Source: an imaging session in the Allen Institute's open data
# More glutamate, less firing: one neuron in visual cortex and 970 sites on its dendrites

When a moving grating appeared in front of this mouse, more glutamate arrived on the dendrites of one neuron in its visual cortex. Glutamate is the cortex's main excitatory transmitter, so the neuron might have been expected to fire. Instead it fired about a third less often than when the screen was plain grey. Its inputs identified the grating's direction on 301 of 302 trials, while its own output said almost nothing about direction.

About four in ten of the cell's firing events came when glutamate surged briefly across its whole sampled dendritic tree. Those surges were most frequent when the mouse sat still and most effective when there was nothing to see. This is one cell in one mouse over 19 minutes. It shows how far a neuron's output can depart from the glutamate arriving on its dendrites.

## The cell and the experiment

A pyramidal neuron in the upper layers of primary visual cortex receives thousands of excitatory synapses. In the usual picture, the basal dendrites around the cell body collect input from layer 4 and from neighbouring cells. The apical dendrites, which climb towards the brain's surface, collect more of the input from distant areas. Inhibitory interneurons help decide how much of this excitation becomes spikes.

The neuron studied here lay 128 µm below the surface, near the top of layer 2/3, in a four-month-old wild-type male. Its shape and position suggest a pyramidal cell, though no marker confirms this. It carried two fluorescent sensors. A green one, iGluSnFR4s, reported glutamate arriving on its membrane; this sensor can detect the release of single vesicles (Aggarwal and colleagues, 2025). A red one, RCaMP3, reported calcium inside the cell, which rises when the cell fires.

A fast two-photon microscope followed the cell body and 970 glutamate sites at once. Of these, 576 lay on presumably basal dendrites around the cell body, 118–153 µm deep. The other 394 lay on upper, presumably apical, branches 64–106 µm deep. A site is a small patch of release and need not be exactly one synapse. Signal sizes below are percentage changes in fluorescence. A "firing event" is an abrupt calcium rise of at least 15% in the cell body. It probably reflects one or several spikes, and isolated spikes may be missed.

The mouse was awake and head-fixed on a wheel, and had no task. It saw full-screen, full-contrast gratings drifting in eight directions, 40 times each, with 40 blank trials mixed in. Each lasted two seconds and was followed by one or two seconds of grey. One extraordinary minute of the cell's activity is described last and left out of the other results.

## Gratings raise the input and lower the output

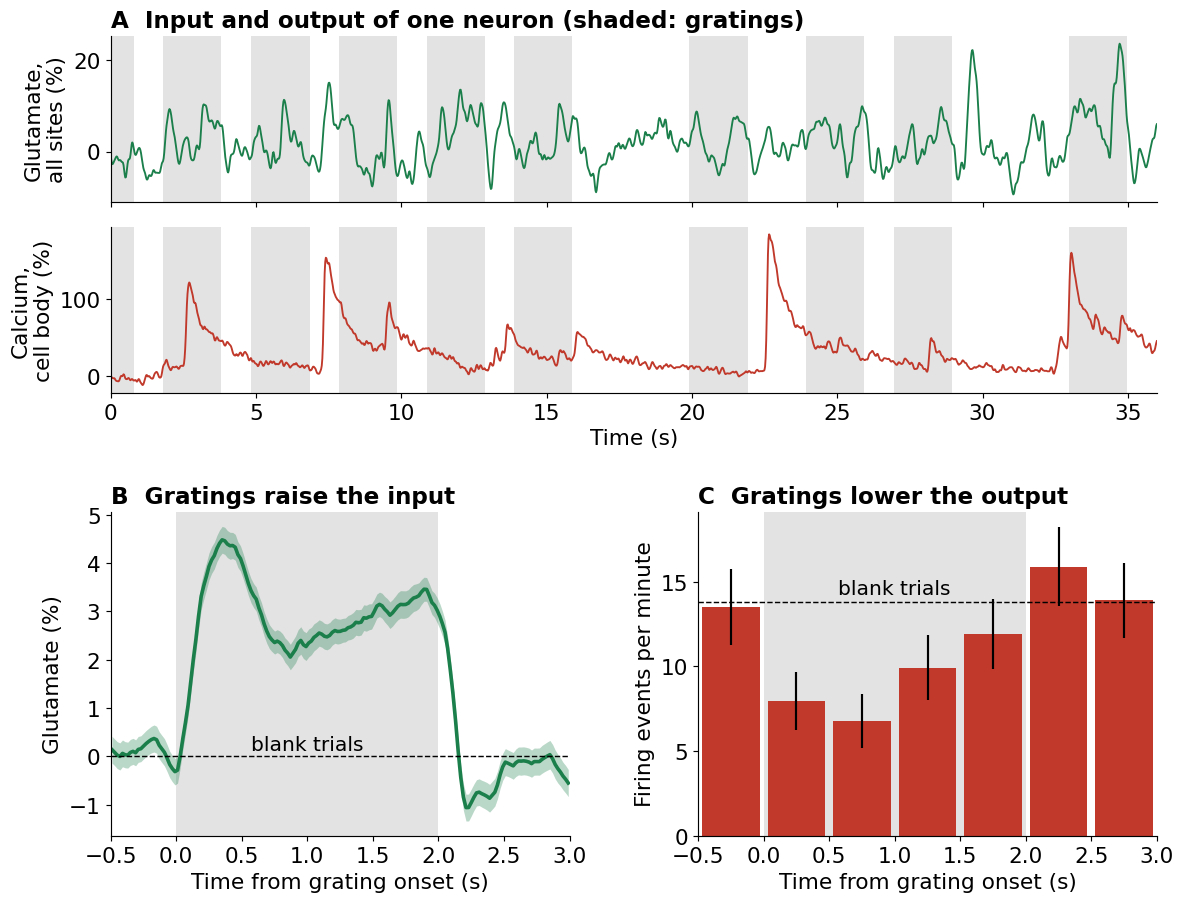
Averaged over all sites, glutamate was 3.0% higher during gratings than during blanks, with a peak of 4.5% about 350 ms after onset (panel B). Every direction raised it, by between 2.0% and 5.0%. The average is small because each grating drives only some sites strongly.

The cell body did the opposite (panel C). It produced 197 firing events in all, at 13.7 per minute on a grey screen and 9.2 per minute during gratings (p = 0.02). The events during gratings were also smaller. Counting both number and size, output fell to 46% of its grey-screen level (p < 0.001). Firing was lowest in the first second of the grating and recovered once the grating ended.

A rebound after each grating could inflate the grey-screen rate. Blank trials gave nearly the same rate, 13.8 per minute, but only nine of them contained any firing, too few to settle the matter. Compared with all the grey periods at least a second after a grating, total output was still halved (p = 0.04), though the drop in event counts alone was not reliable.

The direction that delivered the most glutamate, 270°, yielded only 5.5 events per minute. Another, 0°, yielded 18 per minute, but with so few events the differences between directions could be chance.

The likely cause of the suppression is inhibition, which neither sensor sees. In other work, inhibition dominates visual responses in awake mouse cortex (Haider, Häusser and Carandini, 2013). Large gratings are particularly good at driving somatostatin interneurons, which suppress upper-layer pyramidal cells (Adesnik and colleagues, 2012). This neuron might therefore respond well to a small patch of grating, which was never shown.

## The inputs know the direction

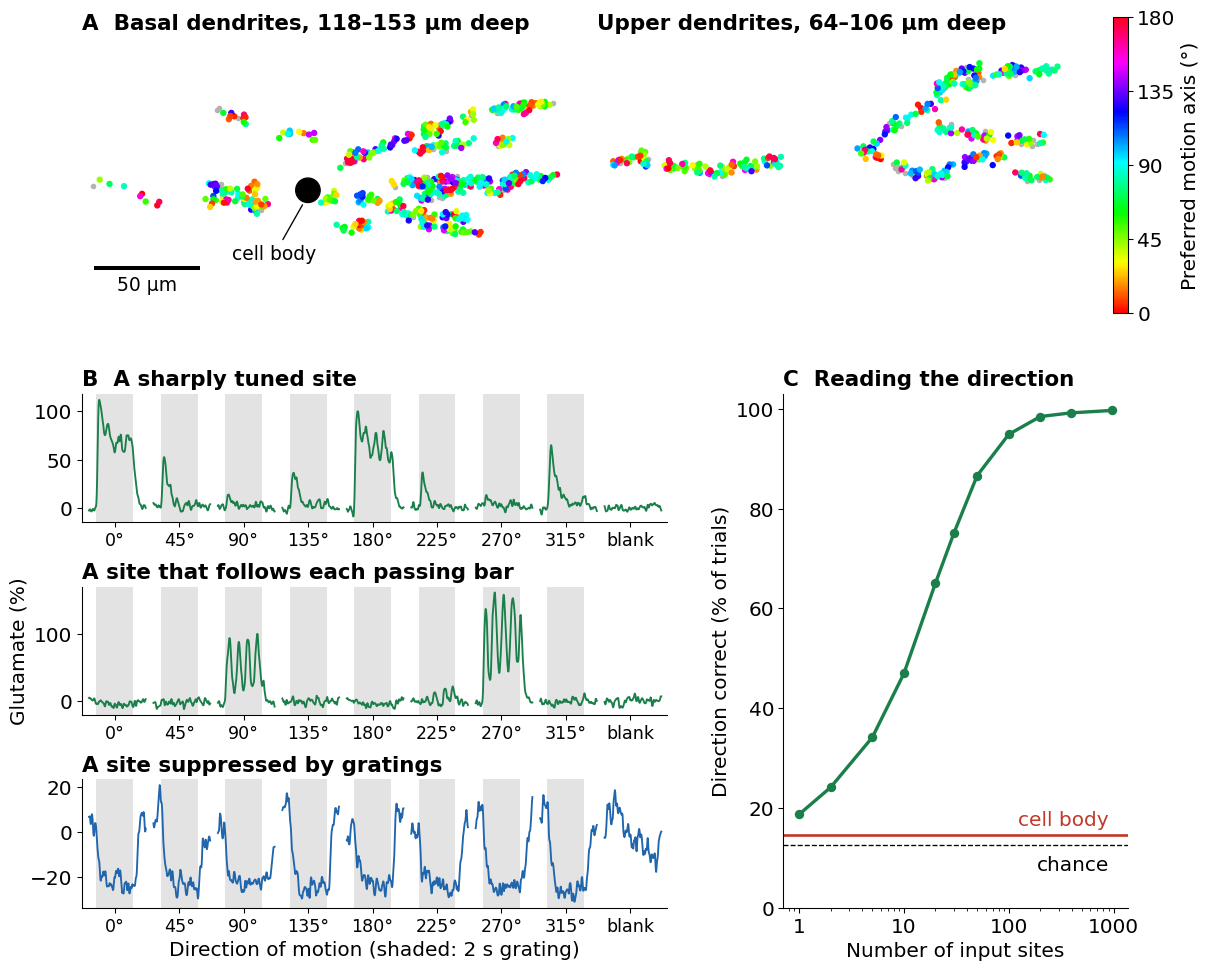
The cell's indifference to direction was not shared by its individual inputs. Of the 970 sites, 883 (91%) responded differently to different directions; none did when trials were shuffled. On trials not used to choose its preference, the average tuned site rose 11% for its best direction, 6% for the opposite one and about 1% at right angles. About three quarters of sites also pulsed, at least slightly, twice a second in step with the passing bars. Panel B shows three of the clearest sites.

Every direction had its supporters. The most popular, 270°, was preferred by 24% of tuned sites, and the least popular by 5%. Preferences were intermingled along the branches (panel A). Sites within 2 µm of each other had similar tuning, with a correlation of 0.51, but this fell to 0.05 at 3–5 µm and vanished beyond. Such short-range likeness could simply be one synapse seen at two adjacent sites. Among 281 sites spaced more than 3 µm apart, 94% were still tuned.

One randomly chosen site identified the direction on 19% of held-out trials, where chance is 12.5% (panel C). Ten sites reached 47%, thirty reached 75%, a hundred reached 95% and all together reached 99.7%. The plain sum of all sites managed only 17%, and the cell body 15%. The information lies in which inputs are active, and adding them with equal weight discards nearly all of it. Broad sampling of differently tuned neighbours would produce just this mixture.

Basal and upper dendrites were similarly rich, with 92% and 89% of sites tuned. The average basal response reached half its height about 30 ms before the upper one. That lead came from a minority of fast sites, which made up 24% of basal sites and 14% of upper ones. Without them, the two sets of dendrites rose together. The fast sites may carry feedforward drive from layer 4, although the axons were not identified.

## Some inputs go quiet, and a few ignore the gratings

Averaged across directions, gratings excited 498 sites (51%) and suppressed 62 (6%). The typical suppressed site fell 5.6% below its blank level, about as much as the typical excited site rose. Forty of the 62 were below blank for all eight directions. The suppressed sites formed 36 separate patches, spread over both basal and upper dendrites. The effect was repeatable: in 46 of 47 cases, a site picked as suppressed in half the trials was also below blank in the other half.

For glutamate to fall, these axons must have been releasing it while the screen was grey. Neurons suppressed by any high-contrast pattern have long been reported in the visual system, typically as 1–5% of cells (see Millman and colleagues, 2020). Such neurons could be the source, as could ordinary neighbours inhibited in the same way as this cell.

Could the cell be quiet during gratings because it listens mainly to these inputs? The recording gives that idea no support. Higher glutamate at the suppressed sites did not make firing more likely in the next moment.

Only 37 sites (4%) showed no tuning, no overall response and no pulsing with the bars. They were not merely the faintest, since 16 had better than median signal quality. They may prefer patterns that were not shown, or carry something other than vision.

## Firing often comes with sudden, shared surges

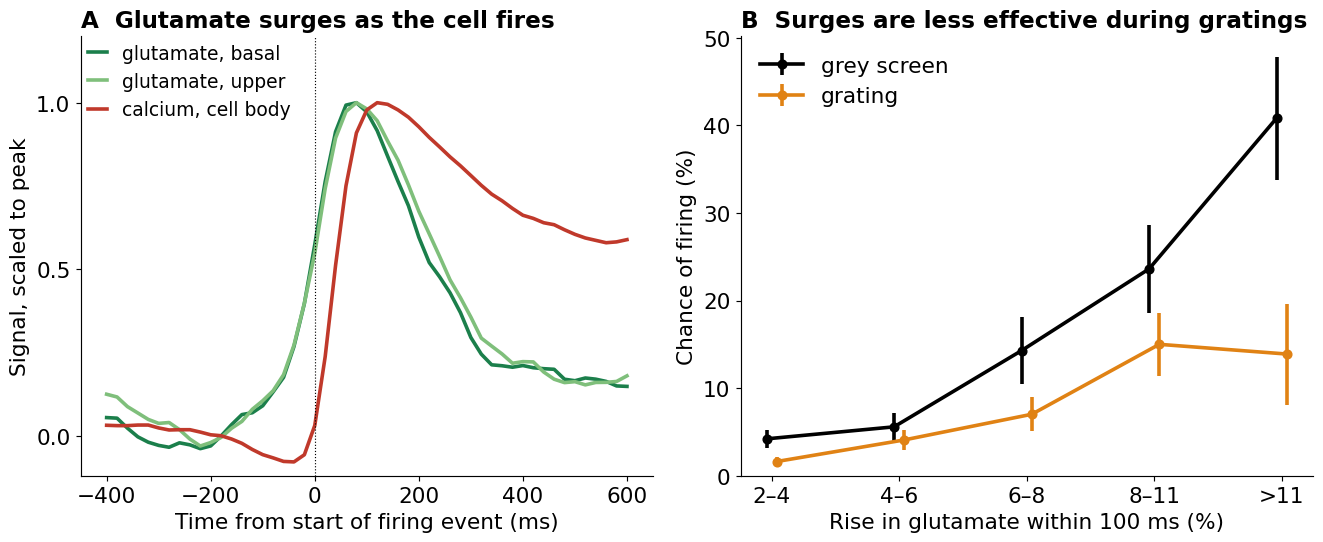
The summed input was never steady. About 29 times a minute it jumped by at least 6% within 100 ms, which is twice the average effect of a grating. These surges faded within about 400 ms. They needed many inputs to act together: when each site's responses were shuffled among repeats of the same stimulus, 485 surges dwindled to two.

Surges spanned the sampled tree. On a grey screen, total basal and total upper glutamate correlated at 0.89, and 72% of sites rose reliably during surges detected on the other set of dendrites. Suppressed and unresponsive sites rose too. Surges were not a by-product of the cell's own calcium, because most came without any firing. Nor did they line up with movement of the tissue.

Of the cell's firing events, 41% coincided with a surge, against 10% expected by chance. Around the average event, glutamate reached half its peak about 45 ms before calcium did, and did so in basal and upper dendrites at nearly the same time (panel A). The two sensors differ in speed, so this is not an exact delay.

A rise in input mattered more than its sustained level. Mean glutamate over the preceding half second did not distinguish firing moments from other moments: it scored 0.49, on a scale where 0.5 is chance and 1 is perfect. The rise over the last 100 ms or so scored 0.68, or 0.61 when taken 40 ms earlier to avoid overlap with the firing itself. A plausible reason is that sudden excitation can briefly outrun inhibition, while steady excitation is matched by it.

The link was loose, however. Only 16% of surges came with firing, and most firing events came without a full surge. Unsampled synapses, local dendritic amplification and lapses in inhibition could each supply the remainder. Some of the shared signal may also be glutamate spilling over from synapses on other cells, so a surge is best read as a burst of local network activity.

## A surge is less effective while a grating is on

Gratings did not remove the surges. They occurred 30 times a minute during gratings and 27 times a minute on grey. What changed was their success. On grey, 49 of 205 surges (24%) came with firing; during gratings, only 32 of 307 (10%) did. For the steepest surges the figures were 41% and 14% (panel B above). Surges in the first 400 ms of the visual response were especially poor, succeeding 5 times in 85.

Allowing for surge size, movement, recent firing and the decline in firing late in the session, a grating cut the odds that a rise in glutamate came with firing by about 40% (odds ratio 0.60; 95% interval 0.39–0.93). Without the moments just after grating onset and offset, the estimate was similar but no longer reliable (0.65; 0.34–1.21).

This is the session's most direct evidence that vision changes how the cell converts input into output. Inhibition could do so by pulling the membrane away from threshold, or by making it leakier so that each synaptic current counts for less. Alternatively, visually driven surges may land on weaker synapses than spontaneous ones do. The sensor measures the glutamate that arrives and cannot tell how much current it produces.

## Fidgeting smooths the input

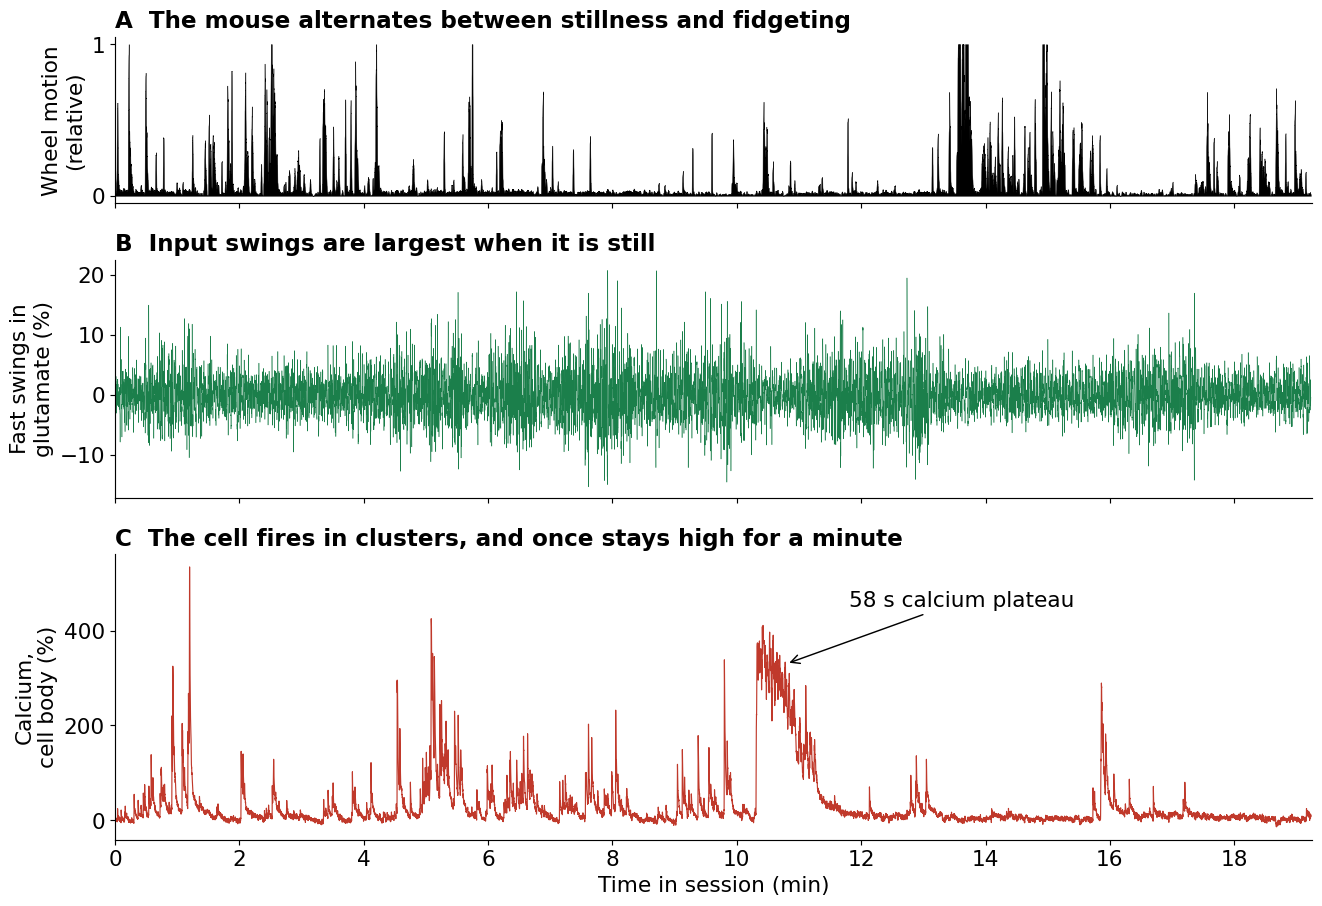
The mouse hardly ran. It alternated between sitting still and nudging the wheel, and it spent 41% of the time moving or within about three seconds of a movement. Even this slight activity went with a large change in the input (panels A and B). Surges fell from 38 per minute in stillness to 16 per minute during fidgeting, and fast swings in glutamate shrank by 29% (both p ≤ 0.001). Motion artefacts would be expected to enlarge the swings. The response to gratings barely changed, at 3.0% in stillness and 3.2% during fidgeting.

The cell's high grey-screen firing belonged mainly to stillness. In the still mouse, it fired 17.5 times a minute on grey and 9.7 times during gratings. In the fidgeting mouse the rates were 7.8 and 8.5, with no detectable suppression (p = 0.01 for the difference between states). Gratings may therefore mainly remove the extra firing that quiet rest allows. The contrast is fragile, however. In the first ten minutes, when the cell did most of its firing, gratings lowered the rate by 40% in stillness and 17% during fidgeting, a difference that could be chance (p = 0.3).

Other work shows that slow, large voltage swings in cortical neurons subside with arousal (reviewed by Larsen and Waters, 2018). Arousal is accompanied by activity in the cortex's noradrenaline and acetylcholine fibres (Reimer and colleagues, 2016). The surges are probably the synaptic side of those swings. No pupil measurement was available, so arousal is inferred from the wheel alone.

## A minute of high calcium without extra input

Ten minutes into the session, just after a grating ended, a surge arrived and the cell's calcium rose as it often had. This time it stayed up (panel C above). It held near 300% above baseline for half a minute and, apart from brief dips, above 100% for 58 seconds. No other stretch above 100% lasted even eight seconds. Calcium rose in the basal and upper dendrites as well.

Average glutamate stayed within about 2% of its level before and after, and the inputs correctly identified all 17 gratings shown during the episode. A seizure or a spreading wave of depolarisation is therefore unlikely, since either would be expected to flood the dendrites with glutamate and disrupt their tuning.

Yet the input did change. Surges almost stopped, with only three in the next 40 seconds, against 31 in the minute before the episode and 42 in the minute after it. Fast swings in glutamate halved (panel B above), as they might in an aroused mouse. The smoothing began as calcium rose, although the mouse did not move until six seconds later. The episode thus coincided with a change in the surrounding circuit, and its cause need not lie within this one cell.

Afterwards the neuron was far quieter, with about 4 events per minute against 17 before. Surges became only moderately rarer, falling from 34 to 23 per minute, but their success dropped from about 20% to about 5%. The inputs kept their tuning (median correlation 0.82 between before and after). The few remaining firing events showed no clear suppression by gratings, so that result rests on the first ten minutes.

One guess is that a shift towards arousal tipped the cell into a self-sustaining depolarisation, followed by a lasting drop in excitability. Another is a brief membrane injury from the laser, though that alone would not explain the smoother input. The episode may not even have caused the later quiet, since surge success was already down to 14% in the two minutes before it. The red sensor's resting signal also faded by about 40%, mostly from the episode onwards, which may have hidden small events. The cell survived, and it produced another large burst more than four minutes later.

## What this cell suggests

Seen only at its cell body, this neuron would be classed as unresponsive or mildly suppressed. Its dendrites show that it was receiving a precise and stable description of every grating's direction. Its firing depended more on how suddenly glutamate arrived, on whether the screen was empty and on whether the mouse was at rest. The simplest explanation is that full-screen patterns recruit more inhibition than excitation in this cell, while the spontaneous surges of quiet wakefulness sometimes get through. Recording its voltage while varying the size of the grating would test that explanation, and only more cells can show how common such neurons are.

